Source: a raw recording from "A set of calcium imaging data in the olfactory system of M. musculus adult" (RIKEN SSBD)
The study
The authors use in vivo two-photon GCaMP imaging in the adult mouse olfactory system and compare activity during nasal airflow (natural breathing, artificial sniffing or continuous flow) and during odors at several dilutions.

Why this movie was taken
It is the blank (no odor, inferred from the file name) in a concentration series whose other trials use mixtures containing benzaldehyde or valeraldehyde at 1:100 and 1:300. The mouse is tracheotomized, with artificial sniffing at one cycle per 0.6 s (inferred). GCaMP3 (brighter when calcium rises) is in mitral/tufted cells of the olfactory bulb, probably their dendrites in glomeruli (inferred). Both panels show one 509 x 24 µm strip, 0.66 µm per pixel. Top: gray fluorescence, lightly smoothed. Bottom: dF/F against the 48-53 s mean, blurred by 4 µm; black no change, red +30%, yellow +80%, white +150% or more, blue -25%, cyan -50%. 207 frames, 0.106 s apart, each the mean of 3 scans, cover 48.0-69.8 s of a 73 s recording. Stimulus times are not recorded; odor onset in the companion trials is inferred at about 55 s. Motion, bleaching and detector offset are not corrected.

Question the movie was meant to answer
Without odor, does fluorescence in the strip change over time, and if so when, where and with what rhythm?

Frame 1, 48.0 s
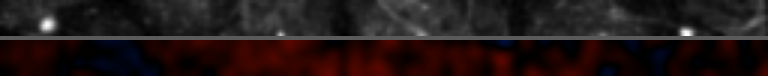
Mitral and tufted cells, the output neurons of the mouse olfactory bulb, probably fill this strip with their dendrites. GCaMP3 makes the gray panel brighter where calcium or sensor is plentiful: diffuse neuropil patches, probably glomerular tufts, are separated by darker gaps and crossed by a few thin processes, probably dendrites. The few compact bright spots could be somata, dendrites in cross-section or sensor-filled debris; brightness alone does not show that they are active.

In each glomerulus, axons of sensory neurons sharing one odorant receptor release glutamate onto these tufts, while periglomerular and short-axon cells shape the response. In other work, many sensory neurons also respond to the pressure of airflow, so sniffing can drive the bulb without odor. Here air is probably drawn through the nose every 0.6 s, about six frames per cycle, and the blank tests whether airflow or spontaneous activity alone moves calcium.

At this moment the dendrites appear near rest. Much of the strip, especially its middle, sits slightly above its own 48–53 s mean, well below +30%, with small patches just under it. That could be a sniff-locked phase of weak shared input, or early bleaching or tissue movement; one frame cannot separate them.

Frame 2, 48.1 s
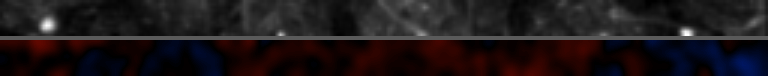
The dendrites show no clear calcium event over this tenth of a second. Fluorescence slips slightly in much of the strip: the middle glomerular neuropil stays weakly above its own mean, but less so than before, while patches toward one end and a broader zone at the opposite end, beyond the bright compact spot, now sit below theirs, still short of −25%.

A fading sniff-driven input could lower calcium this way. In beating heart cells the GCaMP3 signal completes most of its fall in about 0.22 s [PMC4630588], so a drop of about 6 percentage points at that end in 0.1 s is not too fast for calcium clearance. Averaged over such a zone, photon noise is only about 1% per frame and explains little of it. A small shift in focal depth remains possible, since that zone contains thin processes that move easily in and out of the plane. The compact spots hold their positions, arguing against a large sideways shift but not a change in depth. A drop this quick also makes bleaching a poor explanation; only its recurrence every six frames or so would support a sniff rhythm.

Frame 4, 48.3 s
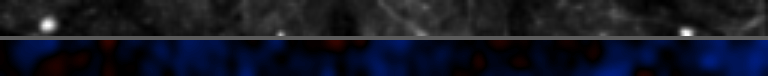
Mitral and tufted dendrites along almost the whole strip now read weakly below their own mean, as a shared decline continues over two more frames. The middle glomerular neuropil, weakly above its mean at 48.1 s, turns mixed and then mostly falls below it. The end that dropped first stays lowest, still short of about −25%, with only small patches elsewhere at or above their means.

Spread over about 0.3 s since 48.0 s, this small fall could be GCaMP3 signal decaying after a weak sniff-driven input shared by many glomeruli. Dim tissue between neuropil patches falls too, but by only about 2–4 percentage points where the patches lose about 3–10; that fits out-of-focus neuropil signal, though a depth shift or brightness change affecting everything could also do it if detector offset mutes the dim tissue. The processes and compact spots keep their positions. Half a sniff cycle has passed, so a rebound over the next few frames would favour a rhythm.

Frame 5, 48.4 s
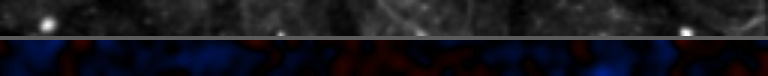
The shared decline is reversing in parts of the strip. In one frame (about 0.1 s), the middle neuropil rises from mostly below its mean to weakly above it, and the far end, lowest until now, returns to near its mean. Other neuropil stays weakly low, including a zone just before the bright spot near that end.

Because the rebound is patchy, a brightness change affecting all the tissue explains it poorly. A new sniff could be driving receptor axons that reach some glomeruli sooner or more strongly; GCaMP3 can begin rising this fast, and the low point fell roughly half a cycle after the start. The far end remains the weaker evidence: its thin process and the dim tissue around it brighten together, as expected if tissue moved back toward focus, though calcium in overlapping dendrites could do the same. The changes are small, about 4 percentage points in the middle neuropil and 9 at the far end, but larger than the roughly 1% noise of a patch average. One partial rebound is still not a rhythm.

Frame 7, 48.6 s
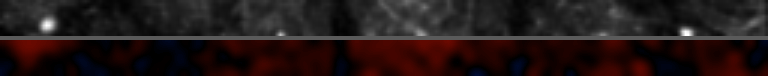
Mitral and tufted dendrites across most of the strip are now in a shared, modest calcium rise, probably the next sniff-driven input. The middle glomerular neuropil and the far end, which turned upward together at 48.4 s, lead the rise at 48.5 s; the patch at the opposite end joins at 48.6 s. By then the zone before the bright spot near the far end, still low at 48.4 s, has also crossed above its mean. The stretch beyond the bright spot at the opposite end stays mixed, so glomeruli may differ in airflow sensitivity or delay.

The sequence of high at 48.0 s, low near 48.3 s and high again, about +3%, −3% and +3% averaged over the strip, now fits one 0.6 s cycle, and the spread over successive frames makes independent photon noise less likely. The dark gap beside the middle neuropil stays near its mean, favouring a neuropil source, although uncorrected detector offset could mute dF/F there. Airflow or breathing could still shift focal depth rhythmically, so repeated cycles are needed.

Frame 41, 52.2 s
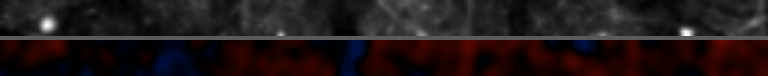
The mitral and tufted dendrites are still cycling weakly with no odor, and the rhythm now looks real. The strip average has peaked about every 0.6 s without a missed cycle since 48.6 s, swinging by about 4–9%. It is high at 51.6 s, low at 51.9 s and weakly high again by 52.2 s, which repeats the 48.0–48.6 s sequence six cycles later with no obvious change in resting level.

The neuropil patches do not peak together. The middle one falls by 51.8 s and is rising by 52.0 s, whereas the patch between the next dark gap and the far-end bright spot climbs to about +11% on average (about +20% at its brightest), stays high through 51.8 s and bottoms near 52.0 s, up to a frame late. A dim stretch nearer the opposite end is up at 52.0 s and low again by 52.2 s. This supports the earlier suggestion of differing delays, probably because glomeruli differ in airflow sensitivity or local inhibition. Lags that stop near patch borders argue against uniform motion, though not against tilting or uneven depth shifts.

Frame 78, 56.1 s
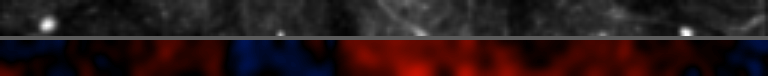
One glomerulus's mitral and tufted dendrites now make the first strong, spatially selective response. The middle neuropil averages near +4% at 55.5 s, jumps to +32% in the next frame, peaks at about +46% (near +70% at its brightest) at 55.7–55.8 s, then falls to about +12% by 56.1 s. The fast rise probably reflects a burst of receptor-axon glutamate driving depolarization and calcium entry; the slower fall combines calcium clearance and sensor decay.

The patch beyond the next dark gap had dipped to about −12% at 53.7 s, an odorless fluctuation slower than a sniff, and is low again at 55.5 s before peaking at +18% about a frame after the middle. Both responses fit the established sniff phase, while neuropil on the other side barely responds. Sharp borders, about 100 µm apart, and brightening without visible displacement make motion a poor explanation.

Timing just after the companion trials' inferred 55 s odor onset suggests a stimulus, such as residual odor or a valve-linked pressure change. A trial mislabelled at the companions' dilutions is unlikely: in all four, two patches nearer the opposite end respond strongly from 55.1–55.4 s, and here they stay silent. A spontaneous burst remains possible.

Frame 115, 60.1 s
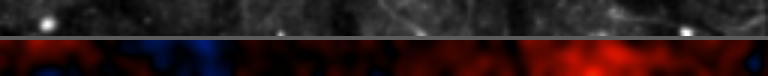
The dominant response has passed from the middle glomerulus to the patch beyond the next dark gap, whose dendrites built up over successive sniffs and are now declining. The neighbour's average peaks climb from +18% at 55.8 s to +36% at 56.5 s and +46% at 57.1 s (above +70% at its brightest), then shrink to +26% at 59.4 s and +17% at 60.1 s, keeping the 0.6 s rhythm. Its troughs stay near +22% around 57 s, so calcium probably clears incompletely between inputs, but sink to about +6% by 59.9 s. The middle neuropil peaks at +21% at 56.5 s, dips just below its mean at 57.3 s and then pulses weakly, reaching +19% at 58.8 s. A third, smaller focus, beside the bright spot at the opposite end, pulses with the same sniffs, up to about +21% at 57.0 s.

The middle glomerulus thus adapts at once while its neighbour first facilitates. In other work, glutamate input to these dendrites can adapt or facilitate over successive inhalations [PMC8059884], so different receptor or synaptic dynamics could explain this without extra inhibition. Residual odor or a persistent airflow change could drive it; one spontaneous burst now seems less likely. The compact spot at the neighbour's edge brightens and dims with it, so a local focus contribution remains possible, but the sharp border at the gap favours glomerulus-specific calcium.

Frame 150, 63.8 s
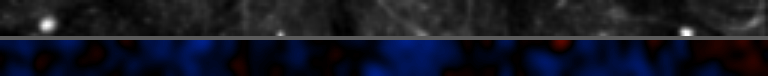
The selective response has ended abruptly, leaving two of the glomeruli slightly below their resting mean while sniff-linked cycling continues. The middle neuropil and the patch beyond the next dark gap still pulse clearly at 61.2 s (about +17% and +15%) and 61.8 s (+14% and +17%), but by 62.2 s both have fallen to their means or just below, and the next sniff at 62.4 s brings only +3–4%. The middle neuropil then dips to about −8% at 62.7 and 63.2–63.3 s, turns weakly positive at 63.6 s and is low again by 63.8 s, keeping the original phase. The neighbour sinks to about −6% by 63.3 s and regains its mean at 63.6 s.

Sniffing therefore probably did not stop; the extra drive did. The neighbour also falls back at about 62–63 s in three of the four companion odor trials, so a transient odor trace or airflow change tied to the same stimulus period fits best. The shortfall may reflect receptor adaptation, reduced glutamate release or inhibition from periglomerular and granule cells; in other work, suppressed calcium in these dendrites is nearly always matched by suppressed glutamate [PMC8059884]. Slow focus drift could also lower both patches.

The far end moves the other way: its peaks grow on successive sniffs, to about +14% at 62.9 s and +13% at 63.6 s, most strongly along its curved process. Dendritic calcium and local focus remain inseparable there.

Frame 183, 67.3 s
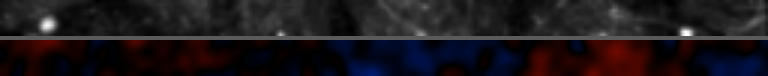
The mitral and tufted dendrites have returned to weak, sniff-linked cycling with no strong selective response left, after slow and opposite changes in two places. The middle neuropil sinks furthest, to about −12% at 64.5 and 65.0 s, with even its sniff peaks at 64.2 and 64.8 s below the mean, then peaks at about +3% again by 65.9–66.5 s. The far end instead keeps its raised peaks, +10 to +12%, until 65.9 s and drops to about +2% at 67.0 s. Sniff-sized cycles ride on both, and the strip is weakly high at 66.6 s, low at 66.8–66.9 s and partly high at 67.2 s. That is the 48.0 s phase about 31 cycles later, so the rhythm probably follows the sniff pump.

The patch beyond the next dark gap again falls late, swinging from about −6% at 66.9 s to +6% at 67.3 s. The middle neuropil reaches only about its mean at 67.2 s, roughly a frame before its neighbour, while neuropil toward the opposite end rises first, at 66.9–67.0 s, so the order of delays persists. Recovery makes lasting bleaching a poor explanation. Adaptation, reduced glutamate input or fading inhibition could produce the dip, but it is strongest in the half crossed by the oblique process, so reversible local focus drift is as likely.

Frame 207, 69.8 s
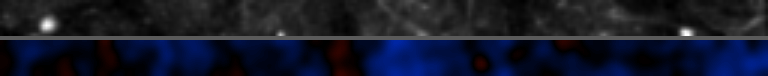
The mitral and tufted dendrites end the recording still weakly following the sniff rhythm. Neuropil across much of the strip is lowest near 69.3 s, recovers by 69.5–69.6 s and falls again by 69.8 s. That keeps the 48.0 s phase about 36 cycles later without a missed cycle, so the underlying drive is probably steady airflow. Focus shifts could mimic it only if they follow the pump; breathing through the tracheotomy would have to match its rate.

The glomeruli now cycle around different levels. The middle neuropil only climbs back to its mean before dropping to about −7% on average, whereas the patch beyond the next dark gap stays weakly positive through its trough, peaks near +7% at 69.5 s and slips just below its mean by 69.8 s. Uniform bleaching cannot explain both; lasting adaptation or inhibition in the middle glomerulus, or local focus drift, could. The neighbour's lag is unclear here, since both turn upward together.

Without a known odor, then, calcium probably shows weak sniff-linked cycling throughout plus one glomerulus-selective episode from about 55.6 to 62.0 s, whose cause is unidentified.

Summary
Sensory axons release glutamate in olfactory bulb glomeruli, driving mitral and tufted dendrites, while local inhibition and calcium clearance shape GCaMP3 fluorescence. From 48 s to the end, the strip cycled weakly every 0.60 s, probably following airflow-driven input; its average swung by about 6% per cycle.

From about 55.6 to 62.0 s two neighbouring glomeruli responded selectively. The middle one peaked at once, averaging +46% at 55.7–55.8 s, then pulsed weakly. Its neighbour beyond the next dark gap built up over three sniffs to +46% at 57.1 s (above +70% at its brightest), then declined sniff by sniff. A smaller focus beside the bright spot at the opposite end pulsed with them, up to about +21%. All three stopped by 62.2 s. Afterwards the middle neuropil sank to about −12% near 64.5–65.0 s and ended near −7%, while the far end was raised from about 62.4 to 65.9 s. Steady airflow plus a transient extra drive fits best, but that drive is unidentified.

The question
Fluorescence does change without known odor. Strip-wide cycling at 0.60 s is present before, during and after the episode, in every neuropil patch, well above the roughly 1% noise of a patch average. A single line through the neighbour looks less regular because slower dips, such as one near 53.7 s, are added to it. The patches keep a fixed order: the far end leads the middle by about 0.06 s and the neighbour trails by about 0.06 s. The same order holds before odor in the four companion trials. In other work most glomerular inputs follow sniffing without odor [PMC7378796], so airflow drive is the likely cause, though pump-linked focus shifts remain possible. Sideways motion is below about 0.1 µm.

The 55.6–62.0 s episode is confined to a few patches, which argues against bleaching or uniform motion. It falls within the companions' response period. Two patches that respond first and strongly in all four companions stay silent here, so a trial mislabelled at 1:100 or 1:300 is unlikely. A trace of odor or a valve-linked airflow change fits better, with spontaneous activity less likely.

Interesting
1. The two glomeruli have different time courses: the middle one adapts at once, while its neighbour builds over sniffs. Glutamate input to these dendrites can adapt or facilitate over inhalations in other work [PMC8059884]; receptor affinity or local inhibition could also differ. The difference and a mean lag of about 0.06 s are clear, their causes are not. Repeated blanks, verified odors and faster scanning would test it.

2. The neighbour's response combines a sustained rise with sniff-sized ripples. Calcium may outlast each input, or dendrites may receive tonic and phasic drive. The pattern is clear; its cause is not. Changing or stopping the sniff pump, with simultaneous glutamate imaging, would separate them.

3. Both glomeruli dip after the episode, and the middle one stays low longest while its neighbour recovers. Adaptation, reduced glutamate release or lasting inhibition is possible, but my confidence is low because the dip is strongest around one oblique process, as local focus drift could produce. A calcium-insensitive red marker would test drift, and blocking GABA receptors would test inhibition.

